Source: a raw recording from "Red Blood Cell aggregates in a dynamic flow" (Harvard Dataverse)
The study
The authors image human red blood cells in their own plasma, sheared by a second fluid stream in a microchannel, and use an automatic method to detect aggregates and label them by size. The collection covers two samples, three hematocrits (5, 10, 15%) and five flow rates, one recording each; sample and temperature are confounded.

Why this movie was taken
It is the 10% hematocrit, 7.5 µL/hr condition for sample #11 at 37 °C (listed shear rate 7.98/s). Transmitted light, 20X, one panel cropped to the blood layer; entraining fluid above, wall below, flow right to left (all inferred). Only the processed video exists. The tint is not a stain or an identity: it codes detected size in each frame, from indigo/blue (smallest) through cyan, green, yellow and orange to red (largest); order inferred, limits unknown. Black circles appear to mark centroids. Touching or overlapping cells can be tinted as one object, so a colour change need not mean binding or break-up. Motionless specks are probably dirt. 60 frames, 0.125 s apart, 0 to 7.4 s, subsampled from 160 frames/s; about 0.54 µm/pixel (inferred). Time since flow onset unknown; no stimulus recorded.

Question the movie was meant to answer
What sizes of red blood cell aggregate are detected at this hematocrit and flow rate, and how do the detected objects move and vary over time?

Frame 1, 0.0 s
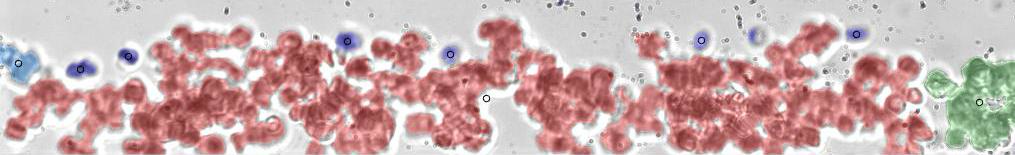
Human red cells are being carried in their own plasma along a microchannel wall, dragged by a faster stream of fluid above them. These flexible discs, without nuclei, carry negatively charged surfaces that repel each other. In plasma, fibrinogen and other large proteins overcome that repulsion at low shear, by bridging membranes or by depletion from the gap between them (the mechanism is still debated), and cells stack reversibly into rouleaux that branch into networks. Shear both brings cells into contact and pulls them apart, so aggregate size reflects a balance; the experiment asks where it lies at 10% hematocrit and about 8/s.

At this moment the balance appears to favour association. Most cells belong to one detected object of the largest size class, spanning nearly the whole field, roughly half a millimetre, with plasma-filled gaps between its clumps and arms. In the close-up, cells crowd and overlap, and some parallel edges could be stacked discs, but a projection through the layer cannot separate adhesion from mere overlap, so this is probably several aggregates merged by detection. A smaller clump lies upstream, if flow runs as inferred. Objects about the size of one or two cells sit along the upper margin, beside the nearly cell-free stream, where cells have fewer neighbours to join.

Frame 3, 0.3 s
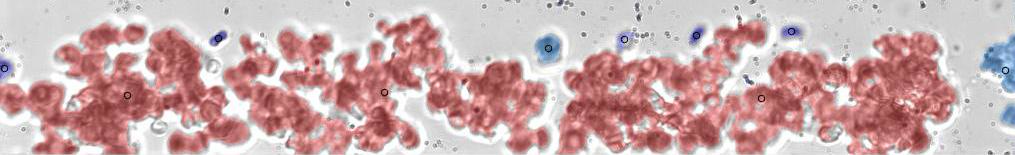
The red cells are being swept right to left, confirming the inferred flow direction, and clumps exchange contacts as they travel. The broad pattern of clumps survives while cells at mid-height move about 40 to 50 µm in a quarter second and those beside the wall only about 20 µm. Neighbours at the same height therefore largely keep together, which adhesion would explain, but unattached cells carried in the same flow layer would do the same.

The giant object did not persist: detection split it into two, then three, as narrow plasma gaps opened at thin, pale links rather than through dense clumps. This supports the earlier suspicion of several aggregates merged by overlap. Weak adhesions may have yielded there, but cells that merely overlapped could also separate. Meanwhile the upstream clump met the cells ahead and was merged with them.

A small knob above a clump became a separate object and drew slightly ahead, at about 220 µm/s. Three blurred small objects nearby moved at only 120 to 160 µm/s, probably at another depth, nearer the slow fluid beside the channel's floor or roof.

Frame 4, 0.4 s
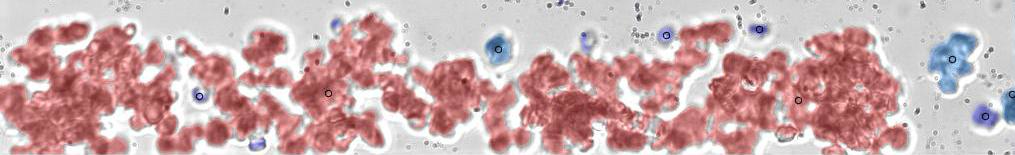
The red cells are being sheared as they travel, because those nearer the wall lag. Upstream, a clump of several cells has come fully into view, advancing at about 220 µm/s, while a small object below it, seemingly the same one seen at the edge before, moved only about half as fast. It is now tinted separately, so shear is drawing the two apart. Whether they had been bound is unclear, since the edge hid any link, and the slower object might also lie at another depth.

The large clumps moved about 25 µm and largely kept their outlines. The gap in the close-up was mostly carried along, but it narrowed as the cells behind approached the trailing cells of the clump ahead, with cells near the wall lying between them. The centroids suggest detection has joined these clumps while dividing the hindmost one elsewhere. Such rapid regrouping probably reflects contact and overlap more than lasting adhesion.

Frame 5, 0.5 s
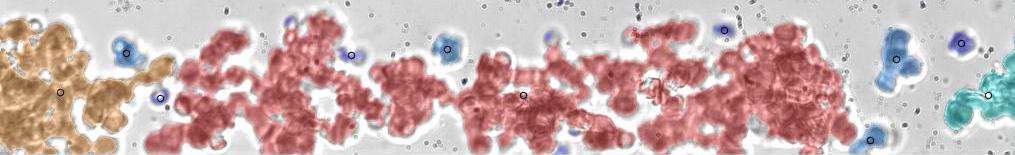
Shear keeps changing which red cells are neighbours, with slower cells dropping behind one clump and being overtaken by the next. The slow object upstream, seen last time lagging below the fast clump, has probably been reached by cells arriving behind it and is now tinted as part of their larger object. At the tail of the big clump, a cell-sized object near the wall is newly separate. It is probably the trailing cell, which advanced only about 14 µm while the clump moved about 27 µm, so a weak adhesion may have failed, or the two merely overlapped.

The free clump of several cells moved about 30 µm and changed outline but stayed together, as adherent cells turning in shear might.

The large clumps otherwise mostly travelled intact, including the one in the close-up. Detection now separates the leading clump at a thin arm and joins those behind. The leading clump's smaller size class partly reflects its passage out of view, not necessarily disaggregation.

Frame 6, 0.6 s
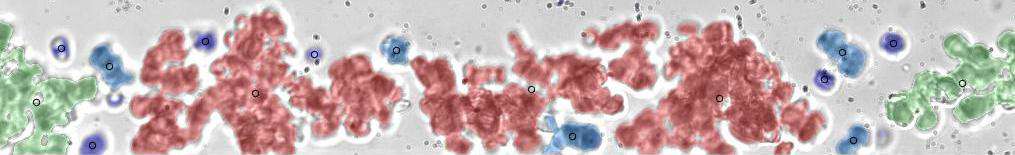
Shear is working on the red cell network at its thin links and along its wall side, while the dense clumps travel about 30 µm largely intact. The giant object is now detected as three. In the close-up, the narrow, pale bridge joining two clumps is no longer continuous, as expected if a junction of one or two cells failed, though a faint untinted outline in the gap may be a cell that detection missed.

Wall-side cells lag: a small group beneath the middle clump, probably part of it before, has its own tint. The trailing cell noted last time moved only about 9 µm, while a small object near the upper margin moved about 36 µm. That difference gives a gradient of roughly 4/s, the same order as the listed shear, though depth may contribute.

The free clump that earlier seemed to stay together now has a cell-sized object tinted separately at its lower end, still close by, so that attachment may have been weak or merely overlap.

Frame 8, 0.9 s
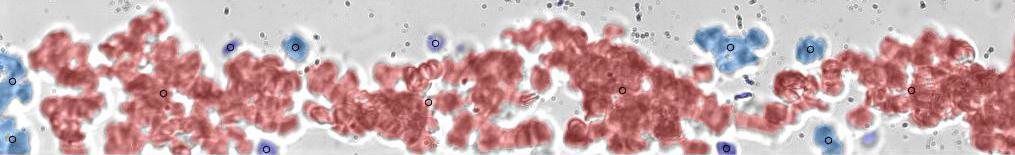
Shear is now bringing red cells together as well as apart, because cells in faster layers catch up with those ahead. A cell-sized object along the upper margin advanced about 36 µm per step, against about 30 µm for the free clump, and is now tinted as part of it. The cell-sized object that left this clump's lower end drew slightly farther away, supporting separation. It is now tinted with the large aggregate, although a pale gap around most of it gives no clear sign of adhesion.

Upstream, another aggregate travelled in. Its rise in size class largely reflects its entry into view. Its leading cells have closed on the tail ahead until they nearly touch or overlap, a contact where plasma-protein adhesion could begin.

The two rear clumps of the earlier trio were detected as joined, then divided again, and a knob above the leading one separated and rejoined, while their dense cores travelled on. That reversibility probably reflects marginal contacts more than true aggregation.

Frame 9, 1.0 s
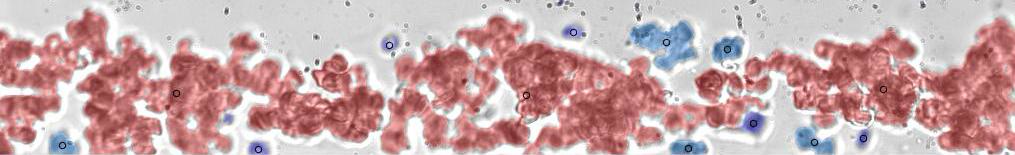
The red cells are exchanging partners across weak junctions while their dense cores travel on. The middle aggregate appears to have divided at its narrow waist, where a plasma gap now opens. Its front part is tinted with the aggregate ahead and its rear part with the one behind. Contacts of one or two cells may have yielded, or overlapping layers slid apart; either way, this is a change of neighbours, with no net gain or loss of cells. The close-up mainly shows the following dense core arriving: its cells still crowd around tiny plasma windows, as an adherent cluster would.

Velocity differences keep feeding encounters. Large clumps moved about 26 to 30 µm, the free clump about 34 µm, and the small object behind it in the faster fluid about 44 µm, narrowing their gap without contact. Two small objects along the upper margin downstream are now probably tinted with the leading aggregate. Near the wall, some cells advanced only about 5 to 10 µm, so clumps above outpace them. None of these contacts yet shows lasting adhesion.

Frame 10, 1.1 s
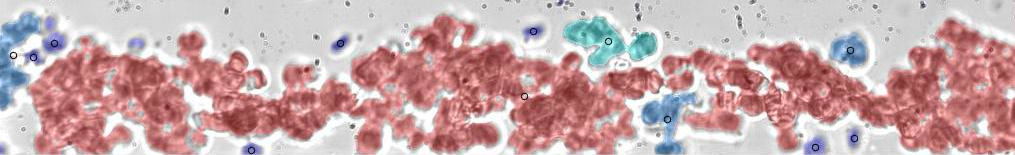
The shear flow is delivering red cells into contact: the fast cell-sized object behind the free clump has caught it. It advanced about 45 µm against the clump's 35 µm, closing the gap noted last time, and the pair is now tinted as one object of a larger size class. They touch at a narrow margin, so adhesion could begin here, but they may only overlap.

The three large aggregates are again detected as one, with a single centroid, through thin contacts, so the size jump probably reflects chaining of dense clumps rather than cells newly bound throughout. Wall-side, the strand trailing the middle aggregate is probably now tinted separately, together with a slower cell near the wall; shear may have drawn it off. A knob above the next aggregate also has its own tint, with plasma beneath it.

The leading aggregate's smaller size class at the exit again partly reflects its passage out of view. The close-up mostly shows another part of the network arriving.

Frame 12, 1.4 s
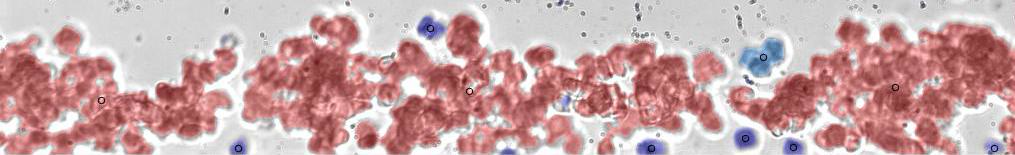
Shear is parting the aggregates at thin links: a plasma gap now fully separates the leading aggregate from the middle one, and another has opened ahead of the rear aggregate. The dense clumps kept moving about 30 µm per step with broad outlines intact, so the single giant object was again probably a chain of marginal contacts. The close-up mainly shows other cells arriving.

The free clump's capture did not lead to a lasting whole. After travelling together, its front is a cell-sized object, while its rear is probably now tinted with the aggregate below. Weak attachments may have failed as the clump turned, though separation of overlapping cells would look similar.

One wall-side cell gives a clearer test: it crept only about 4 µm per step, was briefly tinted with the overtaking aggregate, then reappeared alone. It was never carried along, so this merger was overlap or brief contact, not firm adhesion. Another wall-side cell also dropped out behind the middle aggregate.

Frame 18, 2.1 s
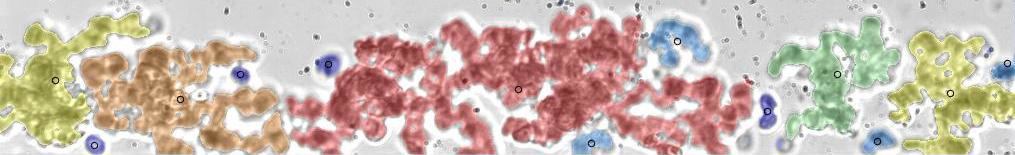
The red cells are rearranging by handing small groups from one aggregate to the next. The dense rear aggregate travelled about 200 µm with its core still crowded, and it lengthened at both ends. Ahead, the lower tail of the middle aggregate pulled away across a plasma gap and is now probably tinted with the rear one. Behind, a group of a few cells closed on its tail and stayed there. Both contacts may be adhesion or overlap.

The middle aggregate's front parted from it, was detected as joined, and is separate again, so some of its fall in size class reflects marginal links and exit from view. A cell moving about 43 µm per step entered its rear pocket, as the close-up shows, still ringed by plasma.

A wall-side cell probably crept only about 30 µm in total as the rear aggregate passed over it. Upstream, smaller, open, branched aggregates arrive with wider plasma gaps, suggesting a locally sparser stretch rather than shear having broken larger ones here.

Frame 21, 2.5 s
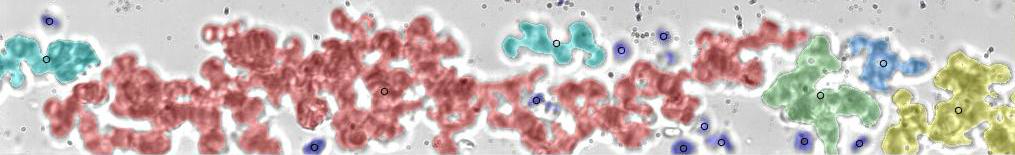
Differences in speed are redistributing red cells at both ends of the dense aggregate. Its upper lobes and front advanced about 40 to 50 µm per step but its lower interior and rear edge only about 30 to 35, so shear is drawing it out while its cells stay crowded. Ahead, the lower branch of the leading aggregate parted from its faster body, lagged near the wall, and is now probably tinted with the aggregate overtaking it. At the front, an upper lobe outran the rest and is now probably tinted with the leading aggregate's arm; the close-up shows two groups joined by a narrow bridge.

The tail came away across plasma and was tinted with a sparser upstream aggregate, so its earlier contact may have been weak. The chain is now tinted with the dense aggregate again, though the upstream aggregate advanced only about 20 to 25 µm per step; the thin link may not last. Another upstream aggregate lost its upper arm.

A two-lobed group above the dense aggregate moved only about 18 µm in the last step, probably at another depth, so its earlier merger was probably overlap.

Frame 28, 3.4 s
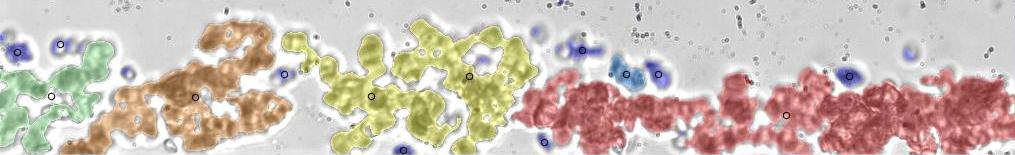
Shear is sorting the red cell aggregates by speed, opening contacts in front of the slower ones and forming them behind. The dense aggregate's upper part advanced about 40 µm per step as it left the field, but the open, branched aggregates behind it only about 26, and the thin link doubted last time is gone: plasma separates them. Behind, another densely packed aggregate follows at about 37 µm per step, compressing the plasma between. Its leading cells now touch or overlap the open network, a contact where adhesion could start.

The open network kept changing its grouping. Its front clump has parted from the body across plasma, seen in the close-up, where a weak junction probably failed.

The two-lobed group, which had only overlapped the aggregate now gone, has probably joined the open one: it travelled over 100 µm at nearly the same speed and now meets it at one end. Adhesion is therefore more plausible here, though a shared slow depth would also explain it. Depth does matter, since a small upper-margin object moved only about 15 µm per step while dense clumps passed below.

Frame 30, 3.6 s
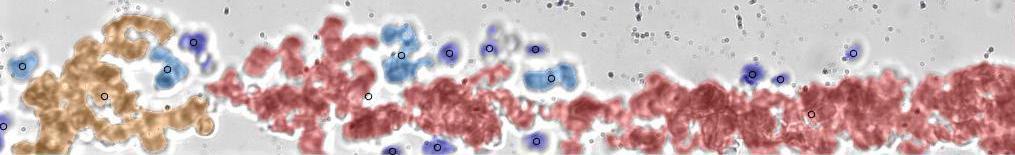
The dense aggregate is overrunning the open network ahead: its front still advanced about 36 to 40 µm per step, against about 25 to 30 for the network. The contact noted last time has spread into a broad overlap, compressing the plasma between them. Detection now groups the network with the dense aggregate's front lobe, which has probably parted from the body behind at a thin neck. The network's jump to the largest size class is therefore mostly cells regrouped between neighbours. Persisting contact makes adhesion possible, but overlap remains an alternative.

Other encounters did not hold. Two small neighbouring objects above the dense aggregate were briefly tinted with it, then reappeared above it as one two-lobed group; they moved only about 23 µm per step, so it probably passed beneath or beside them without firm binding. The network's upper trailing cells probably came away similarly. Downstream, loose cells beside the front clump also changed grouping, as the close-up shows, while the plasma gap behind that clump narrowed.

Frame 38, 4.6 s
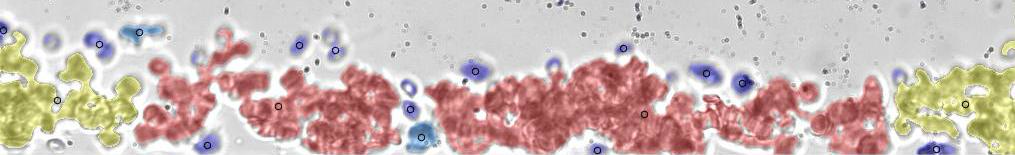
Shear has broken the chain of red cell aggregates at its weakest joint and exposed a new one. The dense body's former front lobe parted from it at the thin neck suspected earlier, leaving loose cells in the plasma between, but stayed with the network it had met. Lobe and network advanced together at about 26 to 30 µm per step while the core behind made only about 22, so the speed difference itself opened the gap. That pairing stayed whole for roughly three quarters of a second, which makes adhesion more plausible, though overlap at a similar speed would look alike.

Those loose cells later bridged the gap, briefly making the chain one detected object. Now a cleft crosses the dense aggregate behind its new front block. Cell-sized objects, probably from the block's rear edge, lie in the cleft, as expected if peripheral contacts yield before crowded cores.

An isolated upper-margin cell kept about 15 to 16 µm per step throughout, so a change in bulk flow need not be invoked. Upstream, an open, branched aggregate enters, its rising size class largely reflecting arrival; downstream, the close-up mainly follows successive cells leaving.

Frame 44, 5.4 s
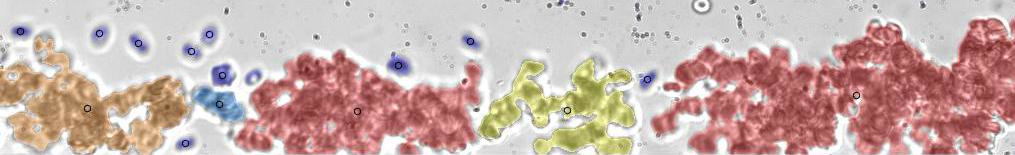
Shear has now opened the dense aggregate at its sparse rear while its crowded core, moving about 22 to 26 µm per step, stays whole. The tail, already loose and branched, came away across a plasma gap. It then split into smaller groups and was detected as one object again, so its internal links are probably marginal. The close-up follows the core's rear edge, then the tail's narrow, branching strands, where cells have few neighbours to hold them.

At the front, the block beyond the earlier cleft has loosened into an open network with a thin rear arm. The core gained on it and they were briefly detected as one, but they are separate again, with a small group, probably from that arm, against the core. Contact was therefore not followed by stable merging.

Behind, another dense aggregate closes slowly on the tail and has probably taken in a small group between them, though its growth largely reflects entry into view. Blurred cells above moved only about 14 µm per step, again suggesting slower depths.

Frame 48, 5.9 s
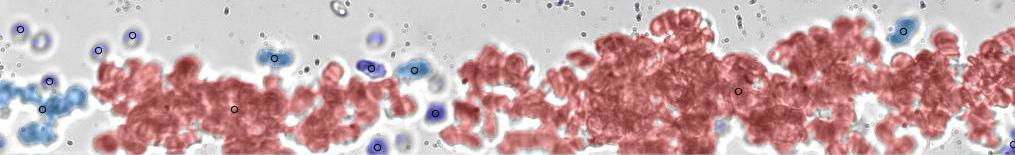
Shear is dispersing the core's sparse tail between two denser red cell aggregates. The tail was briefly detected as one object with everything ahead, then split in two across plasma. The aggregate behind met its rear half, which is now tinted with it, while the front half broke into cell-sized objects, some probably against the core. Its thin links were evidently weak, though the new contacts may again be overlap.

The follower is closing because its leading upper knob advanced about 43, later 38 µm per step, against about 19 for the core's front edge. Its lower front finger managed only about 16, so shear probably deforms or rolls the aggregates internally. Likewise, the core's upper hump moved forward over its front edge without visible rupture, as reversible contacts might allow.

A lone cell in the entraining stream, touching nothing, also slowed, from about 51 to 46 µm per step, so the flow itself has probably begun to weaken.

The small group previously against the core left with the leading network, so that contact did not last. The network's falling size class mostly reflects exit; the close-up follows the follower's dense interior arriving.

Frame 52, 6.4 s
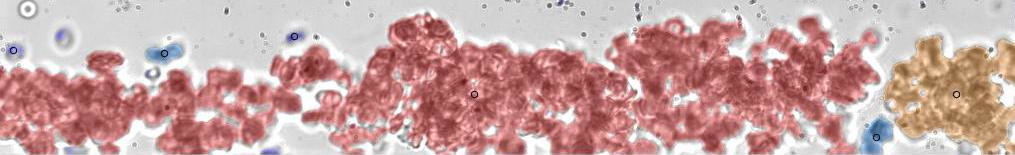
The fast rear aggregate is closing on the slower core, and the plasma between them is now bridged. Its upper hump advanced about 38 µm per step, falling to about 32, while the core's trailing tip made only about 15 to 20. The rear aggregate's leading lobe briefly separated as it lagged behind the hump; now lobe and core are tinted as one object through narrow contacts. Cells could begin adhering there, but this may be overlap. The lone cell in the entraining stream slowed in parallel, from about 45 to 39 µm per step, well away from any aggregate while turning from tilted to nearly face-on, so weakening flow explains the slowing better than crowding.

Farther back, a thin junction gave way to plasma, leaving an incoming aggregate separate. Its lower size class reflects this division and partial view, not disintegration.

A small object above the rear aggregate alternated between separate and merged tints while slowing from about 13 to 10 µm per step, so aggregation is unlikely; it probably lies at a slower depth. The close-up shows looser front strands giving way to crowded cells.

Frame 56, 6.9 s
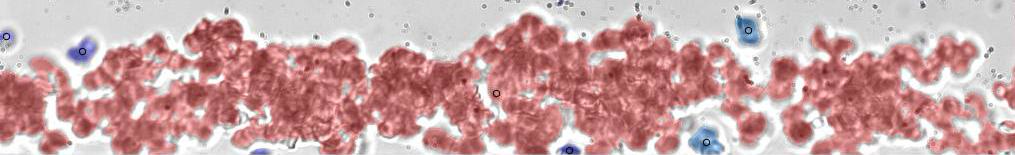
The red cell aggregates are piling up as flow slows, with fast clumps packing into slower ones ahead. The core's rear edge advanced only about 10 to 12 µm per step, while the rear aggregate's upper hump fell from about 30 to 26. The loose strands between were therefore squeezed from roughly 155 to 90 µm. They shortened and crowded rather than scattering, as reversible contacts might allow. Their front link to the core narrowed to an arched arm around plasma, and a small stack on the core outran it and separated.

An isolated upper-margin object also slowed, from about 13 to 9 µm per step, and the layer beside the wall from about 8 to 6, so bulk flow has probably kept weakening at every height. Lower shear would favour adhesion.

The incoming aggregate first reached the largest class while separate, through entry and regrouping of a wall-side group. Loose cells then bridged it to the aggregate ahead, making nearly everything one detected object, again perhaps partly overlap. The close-up shows stacked-looking front cells giving way to crowded interior.

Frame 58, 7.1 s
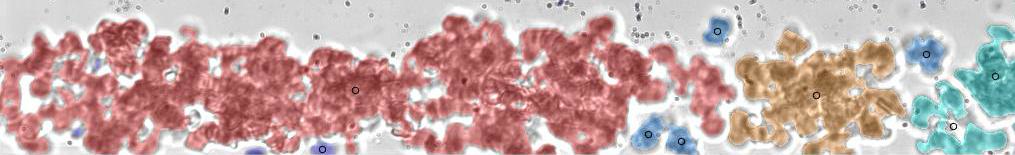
The red cell chain is being compressed in front and stretched behind, because its parts travel at different speeds. The upper hump still advances about 26 µm per step and gained about 24 µm on the slower arched arm ahead, crowding the strands between them. Farther back, upper knobs on the next aggregate move only about 17 and 10 µm, and the last aggregate about 8 to 10.

Behind, thin joints yielded: a plasma gap now isolates the last aggregate, which also lost its upper rear arm and a wall-side group. Its smaller size class therefore reflects regrouping rather than a broken core. A loose C-shaped group in the gap separated, then was tinted again with the faster aggregate, so that contact is marginal.

Two slower objects show how contacts can mislead. One above the front was probably overtaken and tinted with it, yet kept about 11 µm per step. Another, blurred and in the close-up, was newly merged despite moving only about 9. Both probably overlap at slower depths.

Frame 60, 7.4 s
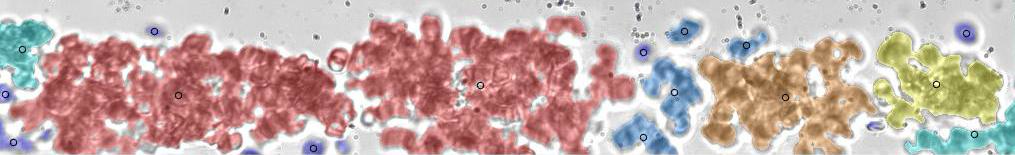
The red cell chain has parted again at a thin joint, while both crowded bodies stay intact. The front and rear aggregates, detected as one until now, are separated by plasma in the close-up. A ring-like cell sits near the break, and facing edges had travelled at similar speeds, roughly 15 µm per step. Marginal contacts therefore probably failed, or overlapping cells slid apart. The upper hump still makes about 25 µm and is now tinted separately as it exits.

The small object overtaken above the front has reappeared alone after keeping about 9 to 10 µm per step, supporting overlap rather than capture.

Behind, the loose C-shaped group detached again across plasma. The last aggregate shed an upper knob, which drew ahead at about 11 to 13 µm against 7 to 9. The next arrival took in a cell group above it and part of a wall-side group, though entry also enlarges it. Upper-margin objects keep about 8 to 10 µm per step, so the slowing has probably levelled off without yet stabilising weak contacts.

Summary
Red cells in plasma stick reversibly, because plasma proteins overcome their surface repulsion (known from other work), while shear both brings cells together and pulls them apart. Crowded aggregates travelled right to left with their cores largely intact, while narrow links, sparse tails and wall-side cells repeatedly changed neighbours.

At 0 s nearly all cells formed one detected object, which split through plasma gaps by 0.3 s. Chains were detected as joined at 1.1 s and parted at 1.4 s. From 2.1 to 3.4 s small groups passed between aggregates, and sparser, open networks arrived. One lobe left its aggregate and stayed with a network for about 0.75 s, outpacing the core behind. From 5.4 to 5.9 s a loose tail fragmented, and its pieces were tinted with neighbours. Between 6.4 and 7.1 s faster aggregates closed on slower ones and compressed the strands between. The resulting chain parted again by 7.4 s. Typical speeds at mid-height were about 23 to 31 µm per step early (upper lobes about 40) and about 14 near the end; next to the wall they fell from about 12 to 6.

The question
The movie answers this partly. Detected objects span the whole size scale, from single cells to chains hundreds of micrometres long. The largest class begins near 4,000 µm² of projected area and reached about 24,000 µm² (6.9 s). It holds about three quarters of the detected area on average, but less than half at 2.1 and 3.4 s, when intermediate sizes are clearest. Objects travel downstream at different speeds and often change class, through visible parting at thin links, regrouping, or entry and exit.

True adhesive size remains uncertain, because overlapping cells are merged: parts of one detected object moved at speeds differing about threefold (1.1, 6.9 s), and small objects tinted with a larger one at 7.1 s were alone again at 7.4 s. A related study by the same group used a channel 60 µm deep and reports such overlap, averaging over time and space to reduce it (PMC6053157). In single recordings of this sample at 5, 7.5, 10 and 35 µL/hr, the largest class holds about 83, 76, 38 and 4% of detected area. That agrees in direction with larger aggregates below 10/s at 10% hematocrit (PMC6053157), but fewer cells also fill the field at higher flow, so less overlap contributes. One field and one recording cannot establish a stable distribution.

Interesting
1. Cores outlasted thin links. Multiple contacts per cell may strengthen cores, while links of one or two cells fail first. Moderately sure of the pattern, less of adhesion. Test: confocal imaging at stepped shear, comparing plasma with protein-free buffer.

2. The flow weakened late. A lone cell in the entraining stream slowed steadily from about 54 to 39 µm per step between 5.1 and 6.4 s, and wall-side and upper-margin cells slowed too, so crowding is a poor explanation. The 5 µL/hr recording also slows, which suggests unsteady pumping, a known problem of syringe pumps at low rates (PMC7231304). Lower shear could favour larger aggregates. Quite sure of the slowing, unsure of its cause. Test: tracer beads and pressure recording, with size compared against instantaneous shear.

3. Single cells recur along the upper margin and wall, while aggregates fill the middle. Stronger local shear, fewer neighbours or depth could explain this. Moderately sure of the pattern; depth is unresolved. Test: depth-resolved velocity and cell maps, with aggregation blocked.

